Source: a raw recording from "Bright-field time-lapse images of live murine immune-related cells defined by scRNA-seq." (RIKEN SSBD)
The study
The depositors filmed single live mouse cells in bright field, then isolated each with an automated cell picker and profiled it by single-cell RNA sequencing, which assigned its type. One set covers three cell lines (T cell, leukemia, hematopoietic progenitor); the other, which includes this movie, covers primary peripheral blood mononuclear cells (CD4+ T, CD8+ T and B cells).

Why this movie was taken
It is one of many recordings pairing a live cell's label-free appearance with its sequencing-defined type; it was not chosen for any event. The cell is a primary B cell. Nikon Ti2-E inverted microscope, 20x objective, one focal plane, greyscale. There is no reporter: brightness is optical contrast and depends on focus. 30 frames, 1 min apart, 0 to 29 min. The field is a 32 x 32 µm crop, enlarged 4x (bicubic) from 100 x 100 px (0.08 µm per pixel as shown), with fixed contrast and no frames dropped or averaged. The crop appears to be re-centred on the cell (inferred), so travel cannot be read. No treatment or stimulus is recorded; medium, temperature and substrate are unknown.

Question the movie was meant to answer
What do the outline, size and internal texture of this B cell look like over 29 min, and do they change or stay the same?

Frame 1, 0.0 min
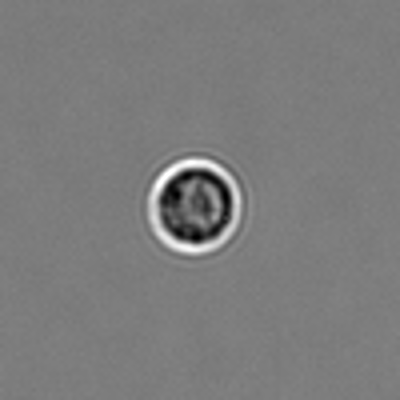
This primary mouse B cell from blood is rounded, compact and unpolarised, as expected of a resting lymphocyte in suspension or only loosely attached. It measures roughly 6 to 7 µm across, depending on where in the bright diffraction rim the membrane lies, and shows no leading lamellipod, trailing uropod or bleb.

In resting B cells generally, a large nucleus packed with condensed chromatin fills most of the volume. The thin shell of cytoplasm holds a few mitochondria and other organelles, and a cortex of actin and myosin under the membrane keeps the cell round. Such cells circulate until antigen binds the B-cell receptor or chemokines and adhesion molecules make them polarise and crawl; growth after activation takes many hours.

Inside this cell, a paler, mottled centre is probably the nucleus with its uneven chromatin, and the darker patches near the edge, on one flank and at one pole, may be organelles crowded into the cytoplasm. Without a label, and with contrast that depends on focus, neither can be assigned firmly. The smooth, unbroken outline suggests an intact membrane but does not prove viability.

With no recorded stimulus, the recording asks whether this cell holds its shape, size and internal arrangement over 29 min, or whether its cortex and contents rearrange.

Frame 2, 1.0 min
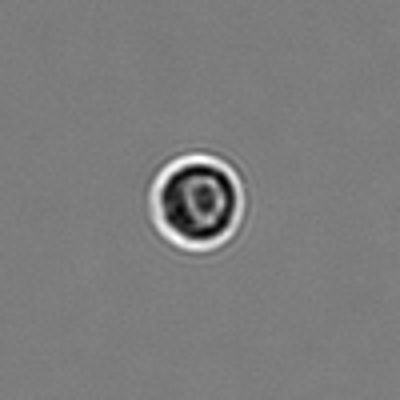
The B cell stays round and keeps its size, but its interior looks different within a minute. The dark patches that lay on one flank and at one pole now form a single broad crescent along that flank. Opposite them, the pale, mottled area has resolved into an off-centre oval with a bright border and a darker core. If this oval is the nucleus, it sits to one side and most of the organelles share the thicker cytoplasm on the other, a common lymphocyte layout.

The cell probably rolled or tilted, showing the same contents from another angle, as a loosely held sphere easily can. A small focus shift could also turn the core dark and sharpen its border. Motors moving organelles or turning the nucleus could act this fast, but one step cannot separate these causes. The outline flattens slightly beside the crescent, yet no protrusion forms, so there is no sign of crawling polarity.

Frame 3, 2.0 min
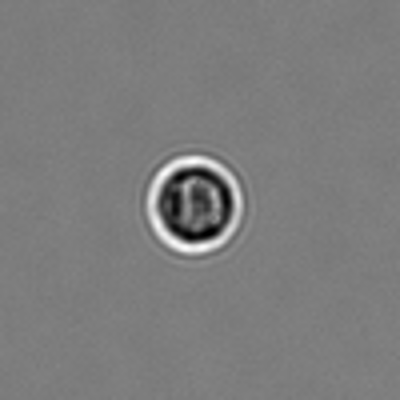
The B cell's contents seem to have turned together, which strengthens the earlier idea that the cell rolls or pivots. The boundary between the probable nucleus and the dark cytoplasm was slanted and now stands nearly upright, and the interior as a whole matches the previous minute best after a turn of only about 15 to 20 degrees. A focus change alone would not turn both features in the same direction. Either the whole loosely held cell rotated, or motors turned the nucleus and organelles as a unit inside a stationary cortex; with no fixed surface mark, the movie cannot tell which.

The view also changed beyond a simple turn: the crescent narrowed to a short band, and the oval became broader with a paler, mottled core. Some tilt or refocusing probably contributed.

The slight flattening beside the crescent is gone and the outline is round again. Cortical tension could restore it, or the flat patch may have turned out of view. The cell's size is about the same and no protrusion has formed.

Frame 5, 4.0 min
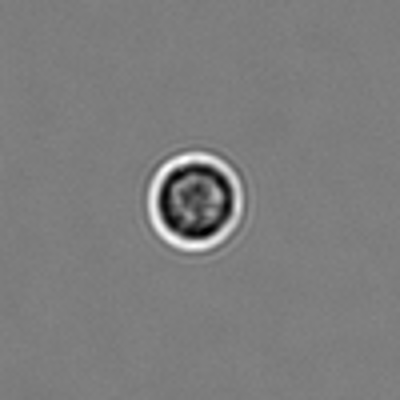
The B cell has probably tipped toward or away from the viewer, so its nucleus and organelle-rich cytoplasm, seen side by side at 2 min, now overlap along the line of sight. Within the next minute the dark band and upright boundary vanished, leaving a pale, nearly centred disc with several dark clumps about 1 µm across. By 4 min the darker material lay off-centre, with bright patches on the opposite side, so the cell or its contents kept shifting. Unlike the earlier turn, no single feature can be followed through these steps, and refocusing may contribute.

The clumps could be condensed chromatin: mouse lymphocyte nuclei typically contain compact clusters of pericentromeric heterochromatin. Organelles lying above or below the nucleus would look similar.

The outline shows a shallow flat stretch on one side, but the cell keeps its size and extends no protrusion. Its interior view therefore changes far more than its shape, which fits a loosely held resting cell reorienting rather than polarising to crawl.

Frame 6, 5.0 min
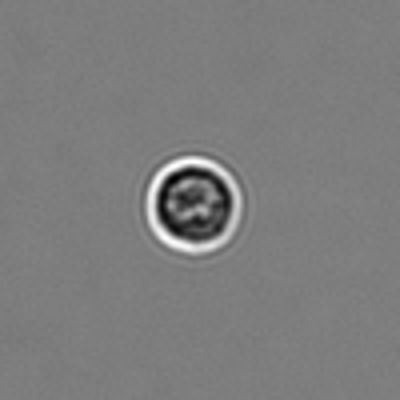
The B cell's nucleus and organelle-rich cytoplasm are probably separating in view again, as if the cell has tipped partway back. The dark central material of 4 min persists, slightly shifted. The bright patches beside it now form a bent band set further in from the rim, and beyond that band a broad darker zone with fine streaks has appeared, resembling the organelle side seen at 1 to 2 min. Contents moving inside a still cortex, or refocusing, could contribute.

A dark wedge points into the bent band. If the band marks the nuclear edge, this could be a shallow nuclear indentation; in lymphocytes generally, the centrosome and Golgi often sit in such a hollow. That identity is a guess without a label.

The earlier flat stretch has softened, and the outline now has a faint blunt corner beside the darker zone. Cortical tension may vary slightly around the cell, or rolling may expose a less round profile. Size is unchanged, and the corner is too small to call a protrusion.

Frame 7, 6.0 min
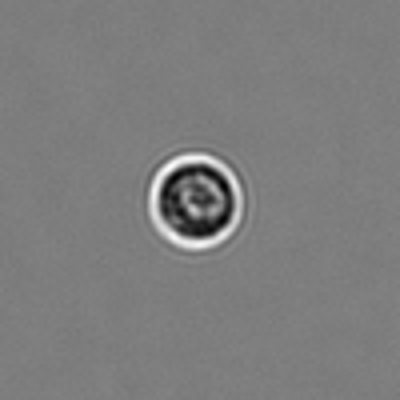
The B cell again shows its nucleus and organelle-rich cytoplasm side by side, as at 1 min, which supports the idea that it is reorienting rather than remodelling. The probable nucleus is now a compact, off-centre oval with a bright border and a dark core. The speckled dark zone and the nucleus have turned together by roughly 65 degrees within this minute, the clearest joint turn so far, and the zone now wraps one flank and the adjoining pole in a broad crescent. Turned by about 25 degrees, the arrangement seen at 1 min matches the present one well, so the same layout has come back. Rolling with some tilt would both move this zone and bring the nuclear edge into view. Rotation of the contents inside the cortex remains possible, and refocusing could sharpen the border.

The wedge suggested as a nuclear indentation cannot be followed with confidence. A narrow gap interrupts the oval's border, but it did not clearly turn with the dark zone, so that interpretation is weaker.

The blunt corner has gone, leaving only slight flat stretches. The cell's size is about the same and it shows no protrusion, so its cortex still holds it nearly round.

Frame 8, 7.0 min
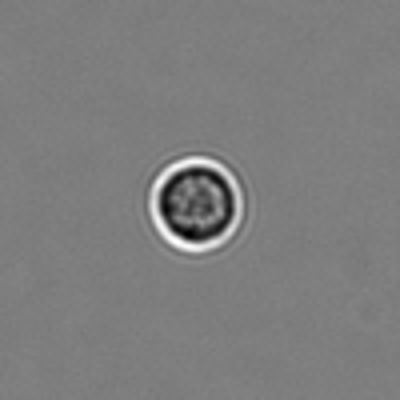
The B cell has probably tipped again, so its nucleus now faces the viewer and overlaps the organelle-rich cytoplasm. Within this minute the broad speckled crescent and the compact oval were replaced by a pale, mottled disc filling most of the cell, much like the end-on view described just after 2 min. Such a return suggests that the cell alternates between views of one lasting arrangement, since dispersing organelles would be less likely to regroup so quickly. A focus shift could also soften the oval's border and lower the contrast.

Two dark spots remain in the rim, at the pole and flank where the crescent lay. They may be the last of the organelle cluster seen edge-on, though neither can be matched to a particular earlier patch. The grey clumps within the disc could be heterochromatin or organelles above or below the nucleus.

The slight flat stretches have eased and size is unchanged, with no protrusion, so the cell still shows no crawling polarity.

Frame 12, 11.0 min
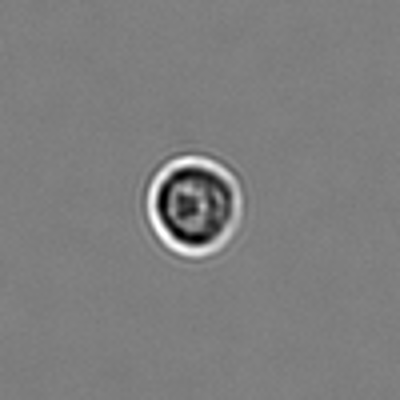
The B cell's nucleus and organelle-rich cytoplasm have come back into side view and then turned together by roughly a quarter turn. By 9 min the probable nucleus was an oval with a dark core at one pole, opposite a speckled cytoplasmic zone. By 10 min that zone had moved to the neighbouring flank and the core had shifted the same way, so they stayed opposite each other through 11 min. This strengthens the case for one lasting arrangement turning as a unit, though whole-cell rolling and rotation inside the cortex still look alike.

The outline has become less round since 10 min, slightly elongated, with a blunt corner and flattened edges beside the organelle zone. A similar corner appeared beside that zone at 5 min, so the cortex there may be softer or under uneven tension. In crawling lymphocytes, organelles gather in the rear uropod, but no uropod or leading edge is visible here, and a tilted profile could also explain the shape.

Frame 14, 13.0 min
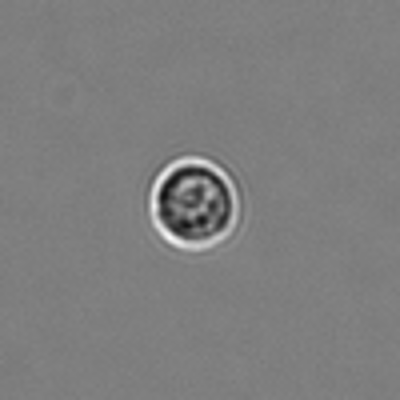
The B cell's nucleus and organelle-rich cytoplasm have turned together again, by roughly 60 to 75 degrees in two minutes, but in the opposite direction to the quarter turn of 9 to 11 min. The speckled zone moved from one flank back to the pole where it lay at 9 min, while the dark core swung the same way, so the two stay roughly opposite each other. This supports the lasting arrangement proposed earlier. A reversal within a minute or two fits a loosely held cell jostled at random better than a steady internal rotation, but it still cannot separate whole-cell rolling from rotation inside the cortex.

Some tilt probably came with the turn. The core opened into a dark ring with a paler middle at 12 min, then faded into a broader mottled area. By 13 min the organelle zone had resolved into separate dark clumps, just under 1 µm, which could be mitochondria or other organelles. The bright rim weakened in the last minute, so a focus shift contributes, and its slightly smaller diameter is not good evidence of shrinkage.

The blunt corner has softened and the outline is rounder, with no lasting bulge beside the relocated organelles. This weakens the idea of a softer cortex there, and no crawling polarity has developed.

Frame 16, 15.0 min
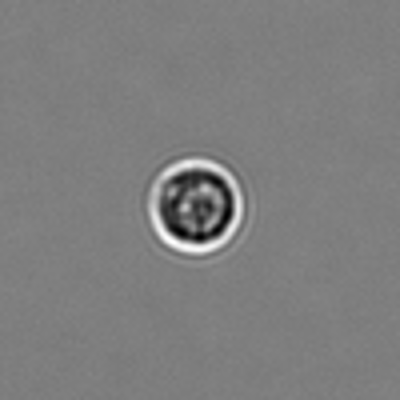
The B cell has probably tipped its nucleus toward the viewer and then partway back, bringing organelle-rich cytoplasm into side view on a different flank. By 14 min the separate clumps had given way to a nearly symmetrical disc, with a dark ring around a pale centre and a dark stem running to the pole where the clumps had been. By 15 min the probable nucleus lies off-centre, and a zone of bright spots and dark streaks occupies the neighbouring flank.

The stem stays toward the same pole during this last minute, so a simple turn in the viewing plane does not explain the change. Tilting about an axis near the stem could, as could organelles moving around the nucleus or refocusing. The stem might be a nuclear fold or a chromatin strand, but this is a guess.

The cell is rounder than at 13 min, and its apparent diameter recovers as the rim strengthens, which supports a focus effect rather than shrinkage. No protrusion forms.

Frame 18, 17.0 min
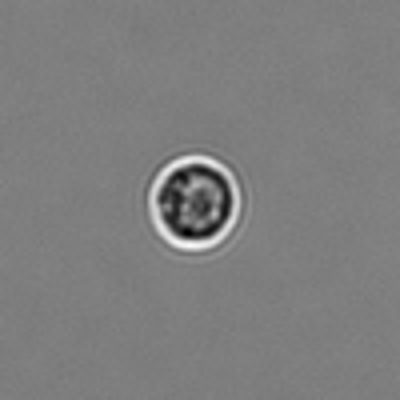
The B cell keeps its nucleus and organelle-rich cytoplasm in side view, and both turn together. At 16 min a slanted boundary separates the streaked organelle zone from the probable nucleus. By 17 min that boundary stands nearly upright, and the elongated dark core has turned with it by roughly 40 to 60 degrees. This is further support for one lasting arrangement, though whole-cell rolling and rotation inside the cortex still look alike. The dark stem of 15 min is gone by 16 min, so a lasting nuclear fold is less likely, unless it has tilted out of view or focus.

At 16 min the outline beside the organelle zone has a blunt corner next to a shallow dent, as at 5 and 10 to 11 min. This recurrence partly revives the idea of uneven cortical tension there. By 17 min, however, the outline is smooth and slightly elongated along the boundary, with the zone still in side view. A brief cortical contraction that relaxed is therefore possible, as is a change of profile through tilt. Size is about the same, and no protrusion persists.

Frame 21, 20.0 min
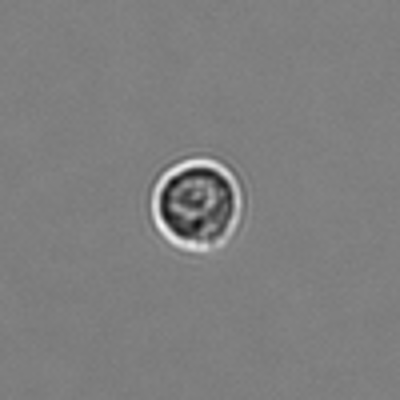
The B cell's nucleus and organelle-rich cytoplasm keep turning together, by roughly 90 to 130 degrees over three minutes, all in one direction. The speckled zone swings fastest in the first minute, from one flank to near the adjoining pole, then more slowly past that pole. The probable nucleus stays broadly opposite. If the compact dark clump in the zone at 19 and 20 min is the same one, it moves about 45 degrees in step with the rest. The nuclear core changes from a slanted bar to a mottled area, then to a dark ring around a bright spot, so some tilt or refocusing probably accompanies the turn.

The outline is flattened and slightly dented beside the zone at 18 min, nearly round at 19 min, then blunt-cornered beside the relocated zone at 20 min, where the rim fades and breaks. This repeated association favours a locally uneven surface carried round by whole-cell rolling, or transient cortical tension near the organelles. The faint gap could be a small membrane irregularity or lie out of focus; no clear bleb or crawling front has formed.

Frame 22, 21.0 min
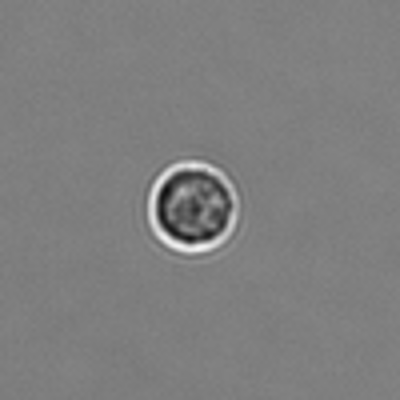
The B cell has probably tipped so that its nucleus and organelle-rich cytoplasm overlap along the line of sight again, as around 3 and 7 min. Within this minute the speckled zone and the ringed nuclear core gave way to a nearly centred, mottled disc with a dark middle and several clumps about 1 µm or less across. The compact dark clump at 19 and 20 min cannot be matched to any one of these, so the in-plane turn can no longer be followed. Lower internal contrast suggests that some refocusing contributes.

The outline is round again, and the blunt corner and broken rim have gone together with the side view of the organelles. This fits a surface irregularity tilted out of profile, or a brief cortical deformation that relaxed; a lasting, growing bleb is unlikely. A tiny dark spot now indents the thinner rim on one flank, perhaps an organelle against the cortex. Size is about the same, and the cell shows no crawling polarity.

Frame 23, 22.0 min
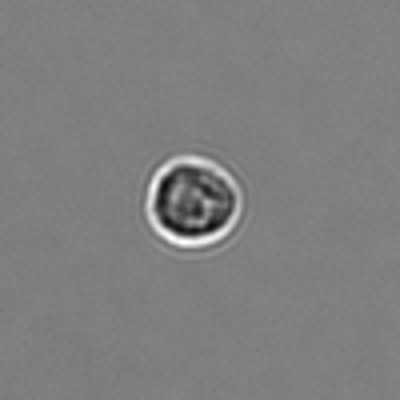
The B cell's organelle-rich cytoplasm has probably come back into side view, and the cell bulges on that side in the least round profile so far. The probable nucleus is again an off-centre oval, partly edged by a bright band with a dark clump inside. Beside it, a streaked zone occupies the opposite flank. The clump lies close to the dark middle of 21 min, so if they are the same structure, a modest tilt fits better than a large turn; refocusing or local organelle movement could add to it.

A dark bar about 2 µm long runs from that flank to the nuclear edge, resembling the wedge at 5 min. This slightly revives the idea of organelles in a nuclear hollow, but remains a guess.

The round outline has become blunt-cornered beside the zone, with flattened adjoining edges. The cell is about 0.4 µm longer along that axis than a minute ago and about 0.2 µm narrower across it, so its shape has changed while its mean diameter has hardly moved. This repeats the association between organelles and cell shape, through uneven cortical tension or a tilted, uneven profile. No distinct bleb or lamellipod is visible, and the tiny rim indentation of 21 min is gone.

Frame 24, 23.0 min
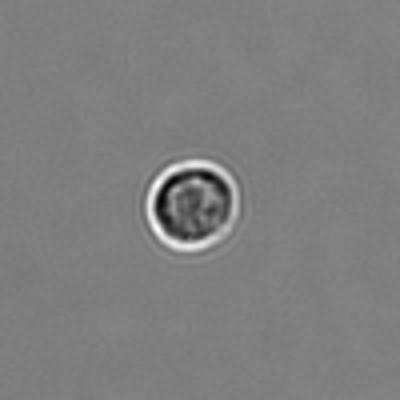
The B cell's organelle-rich cytoplasm has moved from one flank towards the adjoining pole and now looks paler and clumpier, so nucleus and organelles may have turned together again by very roughly 60 to 100 degrees. The probable nucleus stays off-centre on the opposite side, with its bright border shifted the same way, but its core is now broad and mottled. The interior as a whole matches its earlier pattern poorly at any angle, so tilt, and refocusing with the lower internal contrast, must account for much of the change.

The dark bar of 22 min has gone, and a clump just under 1 µm lies within the zone. It could be the bar seen nearer end-on or a separate organelle, so the idea of a nuclear hollow gains no support.

The blunt corner has smoothed out, but the cell is still about as elongated as a minute ago, roughly 7% longer than wide, with a flattened, slightly dented stretch beside the relocated zone. One flattened edge of 22 min could have turned with the contents, yet the long axis of the outline does not lie where the same turn would put it. The shape therefore does not favour rolling in the viewing plane over rotation inside the cortex; tilt or a new, brief cortical deformation would also fit. Size is about the same, and no protrusion has formed.

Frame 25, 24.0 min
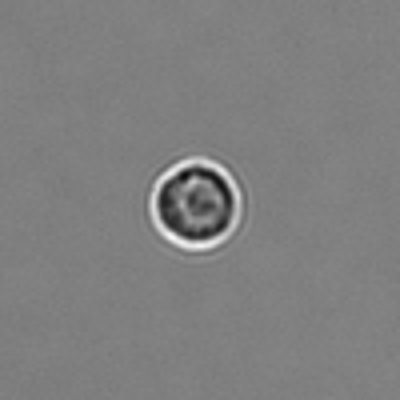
The B cell's nucleus and organelle-rich cytoplasm have come into clearer side view in a nearly reversed arrangement. The probable nucleus is now an off-centre oval with a bright border and a two-lobed dark core. A dark, patchy zone fills the flank roughly opposite the zone of 23 min. The cell may have rolled over, carrying the organelles across the line of sight, or turned by very roughly 120 to 180 degrees; one step a minute apart cannot give the path or direction. Refocusing may also sharpen the nuclear border.

One lobe of the core lies almost where the clump of 23 min was. If they are the same structure, that clump belonged to the nucleus rather than the organelle zone, and the contents moved less than they seem to have.

The earlier flattened stretch has rounded out, while a new one has formed beside the present zone, next to a blunt corner and over a compact dark spot against the cortex. The link between shape and organelles therefore recurs, through a carried surface irregularity or brief cortical tension. Size is about the same, and no protrusion has formed.

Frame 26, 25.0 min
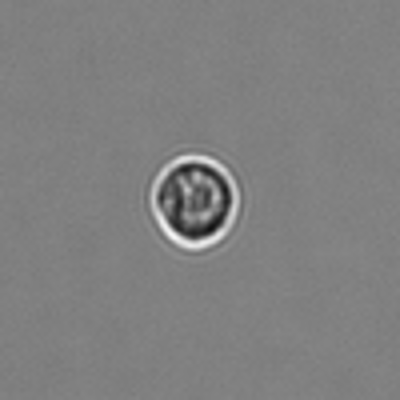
The B cell keeps roughly the same orientation this minute: its probable nucleus stays off-centre, and the organelle-rich cytoplasm stays on the same flank. A large turn like the one proposed for the last interval is therefore unlikely here. The contents still changed in detail. The dark patches in the zone now look like an upright band along the nuclear edge with a paler area outside it, and the two-lobed core has become broader and streaked. A modest tilt, refocusing or local organelle movement could each do this.

The flattened stretch of 24 min has rounded out, and the compact dark spot beneath it has gone, although the organelle zone has not left that flank. The cell now tapers slightly toward one pole, with a straighter edge between that pole and the zone. A surface irregularity carried by rolling in the viewing plane fits this poorly; a brief cortical deformation that relaxed, or a tilted profile, fits better. The cell is only marginally narrower, and the taper is too slight to call polarity.

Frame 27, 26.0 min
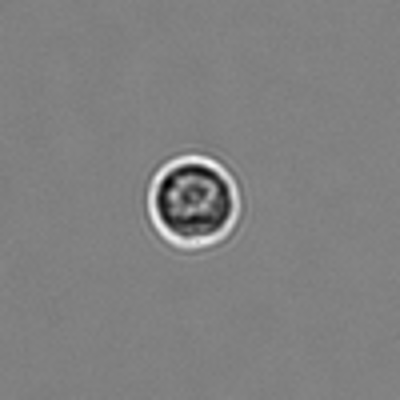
The B cell's nucleus and organelle-rich cytoplasm have turned together by about a quarter turn in one minute, one of the clearest turns so far. The dark band along the nuclear edge and the paler strip outside it have swung from one flank to the adjoining pole, keeping their order. The probable nucleus has stayed opposite, which supports one lasting arrangement. Its streaked core now looks like a dark ring around a paler spot, so some tilt or refocusing probably accompanies the turn.

The taper has largely gone and the cell is rounder, at about the same size. A faint blunt corner and flattened edge lie roughly where the taper and straight edge would be after the same turn. That modestly favours whole-cell rolling over rotation inside a still cortex, although relaxation and a new cortical deformation would look similar. Beside the relocated zone, the rim has a slight dent and a tiny speck, possibly a small surface irregularity. No bleb or crawling front has formed.

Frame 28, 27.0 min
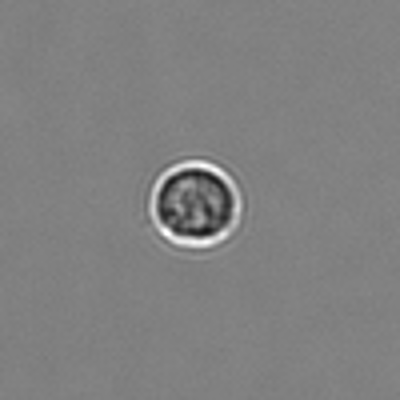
The B cell has probably tipped its nucleus toward the viewer, so that it and the organelle-rich cytoplasm largely overlap, as around 3, 7 and 21 min. The dark band and the ringed nuclear core have given way to a broad mottled disc crossed by two diverging dark streaks. Contrast inside the cell is lower, so refocusing probably contributes. The streaks could be chromatin, nuclear folds or organelles above or below the nucleus, and none can be matched to the earlier band.

Some dark material remains at the pole where the band lay, and small clumps sit against the neighbouring flank. The outline is flattened and slightly dented between them, and the rim brightens locally. This dent lies near that of 26 min, shifted toward the flank, so a surface irregularity may have been carried round by rolling, although a new cortical deformation would look similar.

The cell is about half a micrometre shorter along the pole axis but hardly narrower, which fits a tilted, uneven profile better than overall shrinkage. No protrusion has formed.

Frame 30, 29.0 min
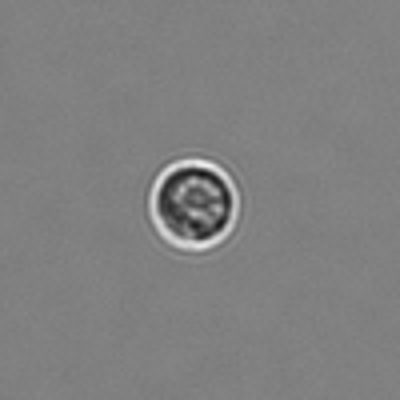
The B cell has probably tipped back from the overlapping view, so its nucleus and organelle-rich cytoplasm lie side by side again. At 28 min a pale arc partly encloses a grey core. By 29 min the probable nucleus is a bright-bordered, off-centre oval with a dark ring around a paler spot, much as at 20 and 26 min, and a streaked zone with a dark clump fills the opposite side. This return fits one lasting arrangement, although refocusing probably sharpens the border.

The flattened, dented stretch had gone by 28 min, and the cell regained most of its length along the pole axis, so the shortening at 27 min was not lasting shrinkage. The outline stays round at 29 min despite the side view, so the organelle zone does not always deform it.

Over 29 min, the cell formed no lasting protrusion while its internal view changed repeatedly. Its apparent diameter drifted down by about 3% (6.9 to 6.7 µm, averaged over the first and last ten minutes) as the bright rim faded, so a slow focus drift probably explains it, though slight real shrinkage cannot be excluded. All this fits an unpolarised, loosely held resting lymphocyte, but whole-cell rolling and rotation inside the cortex remain unresolved.

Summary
This primary mouse B cell behaves like an unpolarised, loosely held resting lymphocyte. In such cells generally, an actin-myosin cortex under tension keeps the surface round, and a large nucleus leaves only a thin, uneven shell of cytoplasm for organelles; in one study it filled about 70% of a resting B cell (PMC8863768). Here the probable nucleus usually lies off-centre, opposite a speckled, probably organelle-rich zone.

The two often turned together: at 1–2 min (about 15–20 degrees), 5–6 min (about 65 degrees), 9–11 min (about a quarter turn), 11–13 min (60–75 degrees back the other way), 16–20 min (roughly 50 degrees, then 110–120, all in one direction) and 25–26 min (about 80 degrees). Between turns they seemed to overlap, at about 3, 7, 21 and 27 min, then separated again, probably because the cell tipped; focus shifts contributed. One lasting arrangement seen from changing angles explains this better than repeated dispersal and regrouping of organelles.

The outline briefly formed blunt corners, flat stretches or shallow dents, as at 5, 10–11, 16, 18, 20 and 22–27 min, but rounded up between them. The departures were largest late: at 22, 23, 25 and 27 min the cell was about 6–9% longer than wide, against at most about 5% before. No bleb, lamellipod or uropod was seen. Another B cell of the dataset put out repeated protrusions, so staying round describes this cell's state, not B cells as such.

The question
The movie answers this partly. Outline and size are answered well: the cell stays nearly round and roughly 6–7 µm across, as at 0, 6, 17 and 29 min, close to the 6.3 µm expected from the mean volume of mouse blood B cells (133 fL, PMC5532204). There is no lasting polarisation. The apparent diameter drifts down by about 3% as the rim fades; slow defocus is the likelier cause, but a second round B cell of the dataset shows a similar drift with a nearly steady rim, so slight real shrinkage is not excluded.

Internal texture clearly changes, often within a minute: compare the dark-cored oval at 6 min, the upright boundary at 17 min, the mottled interior at 23 min and the ringed core at 29 min. Whether the contents truly rearranged is not settled, because rolling, rotation inside the cortex and refocusing can look alike in one unlabelled plane.

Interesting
1. The nucleus and organelle zone turn as a unit, by up to about 80 degrees a minute, and in both directions. Passive rolling of the whole cell is likeliest: a free sphere of this size in a water-like medium should turn by roughly 40–50 degrees a minute from thermal motion alone (a calculation that assumes the cell is not attached), so no motor is needed. Motor-driven rotation remains possible; B cells do rotate their nucleus when they meet fixed antigen (PMC8863768), but none is recorded here. I am fairly confident of the joint turning, less of its cause. A surface-bound bead with nuclear and mitochondrial dyes, filmed in 3D with and without dynein or myosin inhibitors, and alongside fixed cells, would test it.

2. Blunt corners and dents often appear beside the organelle zone. Cortical tension may vary there, or rolling may expose an uneven surface. Confidence is low to moderate: the outline was round at 17 and 29 min despite the side view, and at 22–23 min its long axis did not follow the contents. Labelled F-actin and membrane, with myosin inhibition, would help.

3. A dark wedge or bar met the nuclear edge at 5 and 22 min, but did not persist. It might be a nuclear groove holding the centrosome, as described in resting B cells (PMC8863768). Confidence is low; nuclear, centrosome and Golgi labels in 3D would decide.

